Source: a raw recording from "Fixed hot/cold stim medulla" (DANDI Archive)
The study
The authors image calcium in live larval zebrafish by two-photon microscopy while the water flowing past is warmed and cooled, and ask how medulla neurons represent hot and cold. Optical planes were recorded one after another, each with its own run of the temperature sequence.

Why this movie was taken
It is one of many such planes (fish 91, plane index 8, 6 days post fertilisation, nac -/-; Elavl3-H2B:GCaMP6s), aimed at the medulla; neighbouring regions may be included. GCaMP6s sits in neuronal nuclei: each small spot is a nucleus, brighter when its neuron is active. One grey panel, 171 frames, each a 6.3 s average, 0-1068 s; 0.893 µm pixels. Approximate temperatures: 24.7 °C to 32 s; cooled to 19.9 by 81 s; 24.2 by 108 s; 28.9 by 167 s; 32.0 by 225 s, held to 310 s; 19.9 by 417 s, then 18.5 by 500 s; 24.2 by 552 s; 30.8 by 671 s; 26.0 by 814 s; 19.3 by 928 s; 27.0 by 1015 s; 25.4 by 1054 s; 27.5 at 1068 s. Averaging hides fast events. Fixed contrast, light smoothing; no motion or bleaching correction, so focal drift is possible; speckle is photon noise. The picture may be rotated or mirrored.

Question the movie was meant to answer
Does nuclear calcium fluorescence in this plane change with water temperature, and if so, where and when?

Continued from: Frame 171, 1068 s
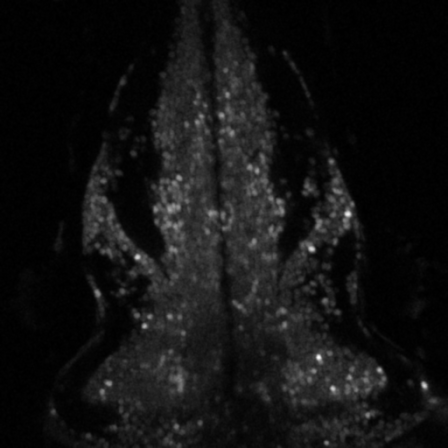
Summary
Temperature probably reaches these hindbrain neurons through sensory pathways known from other work, which places heating-rate, cold-excited and behaviour-driven neurons in the hindbrain (PMC10310322). Firing raises nuclear calcium, so GCaMP6s reports activity with a lag of seconds. Most nuclei stayed dim, while selected groups responded.

During each rapid cooling, activity built up and became widespread near 21 °C (69-75, 408 and 911-924 s). About half subsided while the water stayed cold (421-446 and 924-949 s), the rest held near a plateau, and rewarming then ended it within about 20 s (503-521 and 974-986 s). Warm-phase bursts were less regular: 226, 270, 295, 635, 691, 729, 741 and 1005 s. They came during heating or at constant heat, some with smeared nuclei, so swimming or arousal probably contributed. A few paramedian medulla cells stayed bright throughout, but many were recruited by cold.

The focal plane shifts with temperature, so cold and warm phases partly show different neurons. The groups lit during heat lie about 50 µm nearer the medulla than the inner-lobe groups lit in cold and are probably different cells.

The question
Mostly answered for cooling. Fluorescence changes with temperature most repeatably during cooling, in medulla, central hindbrain, lateral bands and probably cerebellar lobes. Frames at 75, 408 and 911-924 s show recruitment. Three other planes of this fish repeat it at the same stages. So does a plane from a second fish, where neurons join at milder temperatures, so 21 °C is no universal threshold. Part of the response needs falling temperature or adapts; part persists in steady cold until warming begins. Heat responses are unclear: bursts at 226, 635 and 1005 s occur during heating, but those at 270, 295, 691, 729 and 741 s come at nearly constant heat. Temperature-linked focal shifts and unrecorded behaviour prevent a firm separation of thermal coding from movement, or of activity from refocusing.

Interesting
1. *Direction of change matters as well as cold.* At 521 s (21 °C, warming) and 980-986 s (19-20 °C, warming) activity is collapsing at temperatures that recruited or sustained it shortly before. The central hindbrain looks more transient and the tapering medulla more sustained. In the second fish almost nothing persisted in steady cold, so the balance varies with plane or animal. Moderate confidence, because focus drifts during rewarming; vary hold duration and warming rate with focus locked.

2. *Inner-lobe groups may share a drive.* They lit together at 452 s, one side flared more strongly at 471 s, both strengthened in the cold hold before 980 s, and both brightened with the movement near 1005 s. They may combine cold with swimming or arousal. Moderate confidence in the activity, low in its function; record tail movements or motor nerves, and register the cells to an atlas.

3. *Warm bursts may be movement-linked brain states.* Smearing preceded the 1005 s burst, which collapsed by 1011 s although warming continued. In a neighbouring plane of the same fish, a smeared frame was followed by a sharp frame with the same widespread burst, so smearing does not create it. Moderate confidence; image volumes quickly while recording behaviour, and repeat in paralysed fish to separate motor commands and arousal from movement feedback.

